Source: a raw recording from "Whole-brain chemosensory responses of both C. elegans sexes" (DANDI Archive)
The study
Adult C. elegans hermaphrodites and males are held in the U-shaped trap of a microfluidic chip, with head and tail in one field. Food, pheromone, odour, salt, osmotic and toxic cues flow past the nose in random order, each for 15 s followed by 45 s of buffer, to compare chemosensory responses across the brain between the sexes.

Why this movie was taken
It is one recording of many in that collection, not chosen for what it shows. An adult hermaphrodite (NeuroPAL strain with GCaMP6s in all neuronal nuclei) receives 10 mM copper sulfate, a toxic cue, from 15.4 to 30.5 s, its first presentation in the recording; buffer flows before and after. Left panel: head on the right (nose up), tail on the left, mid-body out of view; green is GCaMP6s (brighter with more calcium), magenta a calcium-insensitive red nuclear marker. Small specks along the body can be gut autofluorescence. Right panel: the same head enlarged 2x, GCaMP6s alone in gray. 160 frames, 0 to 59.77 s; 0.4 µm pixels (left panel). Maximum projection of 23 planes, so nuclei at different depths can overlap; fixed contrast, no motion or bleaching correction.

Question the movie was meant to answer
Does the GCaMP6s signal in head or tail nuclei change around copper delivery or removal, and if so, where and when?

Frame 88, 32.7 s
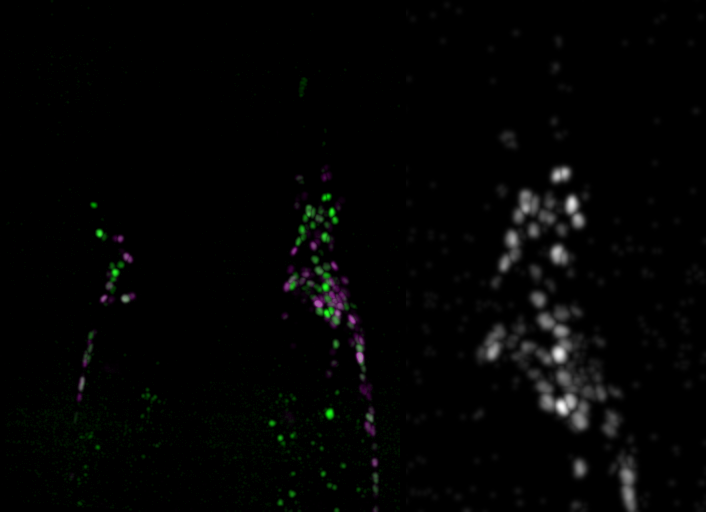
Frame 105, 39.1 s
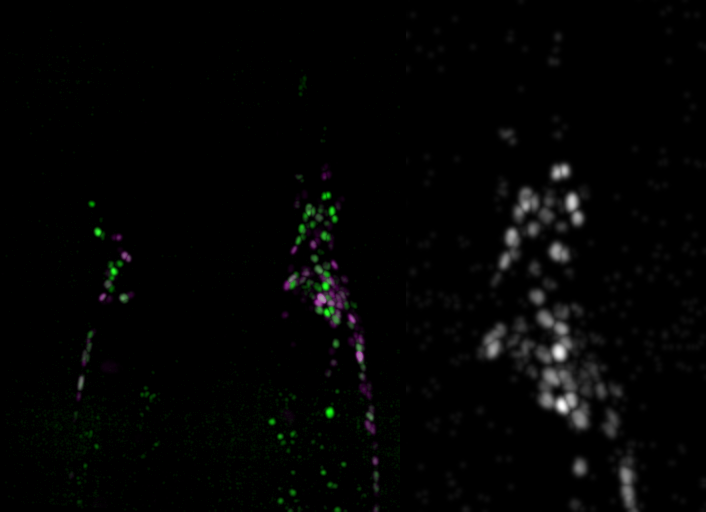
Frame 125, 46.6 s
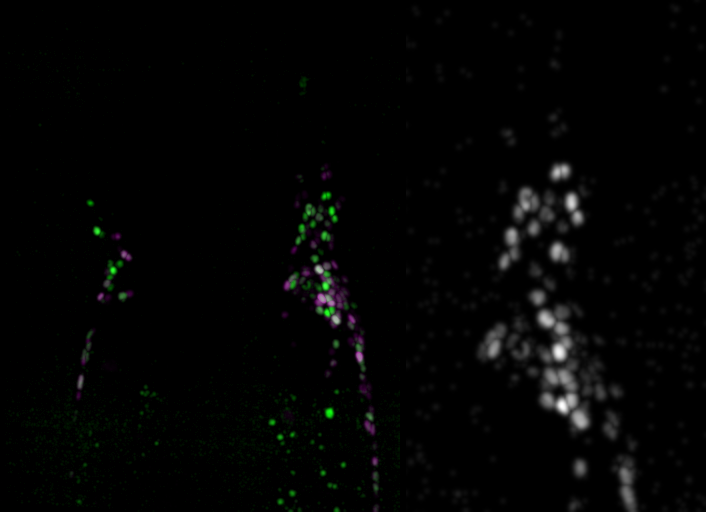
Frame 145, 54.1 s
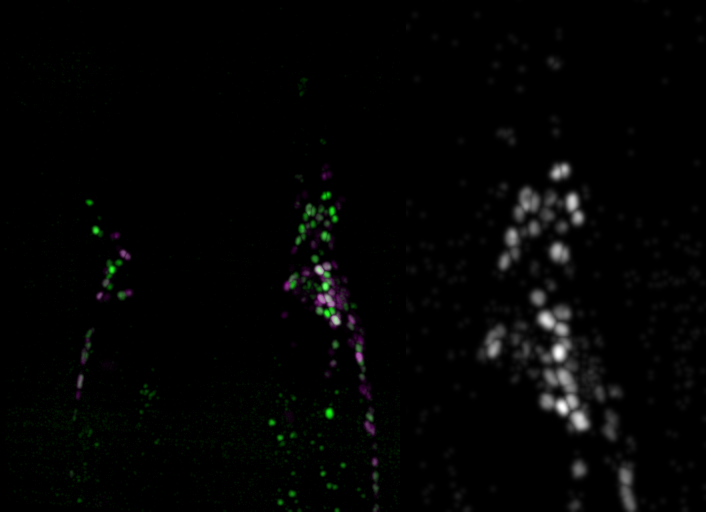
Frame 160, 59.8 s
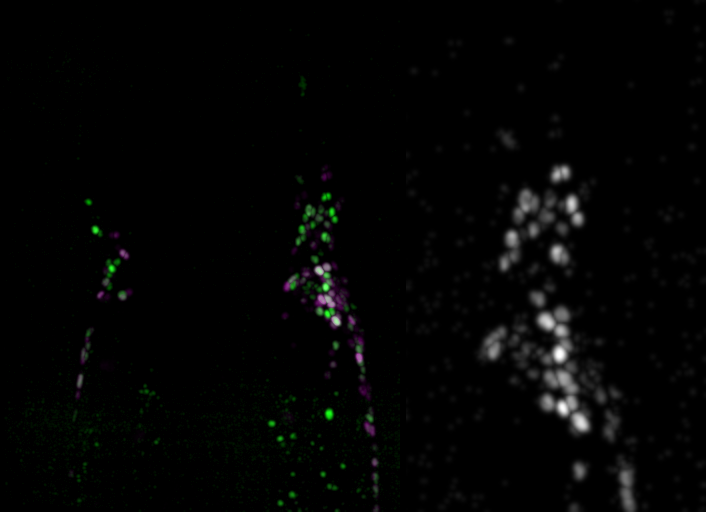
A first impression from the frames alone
One neuron goes from near background to about tenfold brighter after copper removal and stays high through the next state switch. Seen: the nucleus is almost invisible until 33 s, rises from about 33.3 s, plateaus near 37 s and remains well above its start at 59.8 s. It joins neither opposed group at 42 s. Inference: it could be a delayed OFF response to copper or a turn-type motor neuron (RIV or SMDV class) recruited at a transition. Such a long plateau would be unusual for a brief sensory burst.

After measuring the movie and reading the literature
One neuron switches on after copper leaves
In one worm and one trial, 1 of 51 measured head nuclei jumps slightly when copper arrives and again when it leaves, then brightens strongly about 2.5 seconds later and stays bright, but what causes this is untested and none of three other copper-treated worms shows the same pattern.

The tests that would name a cause could not be run: cell identity, single planes, later copper trials in this worm, and a switch from buffer to buffer. What follows is one nucleus, one animal, one trial.

The event is there. At the rear of the head cluster a nucleus stays near background in green until about 33 s, climbs between 33.3 and 37 s to roughly nine to thirteen times its earlier level, and has lost a quarter to a third by 60 s. Copper left at 30.5 s. A sustained fivefold green rise at removal occurs in 1 of 59 nuclei here and 0 of 417 in five other movies.

Could the projection have made it? Depth projection can hide overlap, and the head shifted about 1.4 pixels just before the rise. But the change is one compact spot, neighbours remain, and the nearest one is visible separately. I think displacement unlikely for the surge, though depth movement was not testable. The clip ends before the plateau does, so its length is unknown.

The tenfold figure belongs to the green display. The magenta marker, said to ignore calcium, rises in the same nucleus and varies more than green across cells in five of six movies; one copper male goes the other way. Swapped or mixed channels is my inference. The true size is unknown.

In magenta the nucleus also jumps within about a second of copper arriving and leaving. It is the only 1 of 51 nuclei to do so; control time pairs gave none. Against this, no nucleus among 162 in three other copper worms does so. Sorbitol and salt movies each have one, which chance allows; the sorbitol one begins to rise before removal and the salt one oscillates. Head movements also coincide with the switches, more in the movies that have such a nucleus. Motion, or sensing of flow, is therefore open.

A nearby active nucleus begins to fall at about 31.6-32 s and the opposed group returns at 42 s, so the surge lies between. That fits a turn-type motor neuron; SMD cells peak at such transitions in published work. But the earlier switch near 8-10 s did not recruit this cell, and neither group is identified. I put this at about 40%, a stimulus- or flow-driven cell at about 35%, motion bumps plus a separate state event at 12%, coincidence at 10%.

The source paper was not found. The nearest paper opened is PMC7014571. What remains new is only the conjunction in one nucleus, and it is not replicated. A delayed or lasting motor-type response is otherwise of a known kind.

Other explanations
(1) A neuron driven by each stimulus or flow change, with removal starting a plateau: about 35% (raised after). For: both-switch test 1 of 51, control pairs 0. Against: arrival gave no plateau; 0 of 162 nuclei in three other copper animals; cannot separate copper from pressure without a buffer-to-buffer switch, which is absent here.
(2) Motion at the valve switches makes the small bumps, while the surge is a separate state event: about 12%. For: head steps of 0.6 and 0.4 px at onset and removal equal or exceed the 95th percentile (0.4) here; the three movies with a both-switch nucleus have steps of at least 0.4 px at both switches, the other three do not, which equally fits mechanosensation. Against: no residual shift improved the match; correlation of X with vertical shift is weak (-0.37 raw, 0.21 detrended). Depth shift untested.
(3) Spontaneous coincidence: about 10%. Many nuclei switch without a cue at about 8 and 42 s.
(4) Surge from overlap, focus or non-calcium brightness: about 3%. Stable neighbours argue against; single planes absent; magenta is not an independent control.

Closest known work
Nearest: PMC7014571 (opened in part): immobilised whole-nervous-system imaging; SMD calcium peaks at reverse-to-forward transitions, with rhythms about tenfold slower when immobilised. Same: head neuron recruited at a state change (if X is one). Differs: identified cells, no copper, no both-switch bumps in the passages read.
PMC13661047 (opened in part): restrained NeuroPAL-GCaMP6s worms; ON, OFF and motor clusters, the motor ones responding maximally tens of seconds after bacterial change. Same: preparation, delayed responses. Differs: bacteria.
PMC11326294 (opened in part): RIV/SMDV activity in turns, freely moving, identified.
PMC13277833 (opened in part): AVH and PVQ persist for minutes after repeated aversive stimulation; here one pulse and under 30 s seen.
PMC10617738 (opened in part): turn neurons RIV, SMB, SAA; background.
Left as new: only the conjunction of both-switch bumps and a plateau after removal in one nucleus, unreplicated.

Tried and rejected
Rejected: X is N sliding forward. Rejected: normalising green by magenta (magenta carries calcium and is clipped at 165 in all six movies); magenta values in a check had the wrong full scale. Rejected: bumps are common at valve switches in many cells (5 of 51 at onset and 2 of 51 at removal here, against a control 95th percentile of 5, so not above chance as a population). Rejected as replicates: sorbitol (69,253), since its rise starts before removal, and salt (426,257), since it oscillates. Withdrawn: my earlier 2-of-5 'same kind' count, which used a loose definition. Posterior (352,325) changes at both switches but fluctuates throughout. The step search is a guide only, though it recovers X. Not possible: planes, identity, later trials, buffer-only switches.

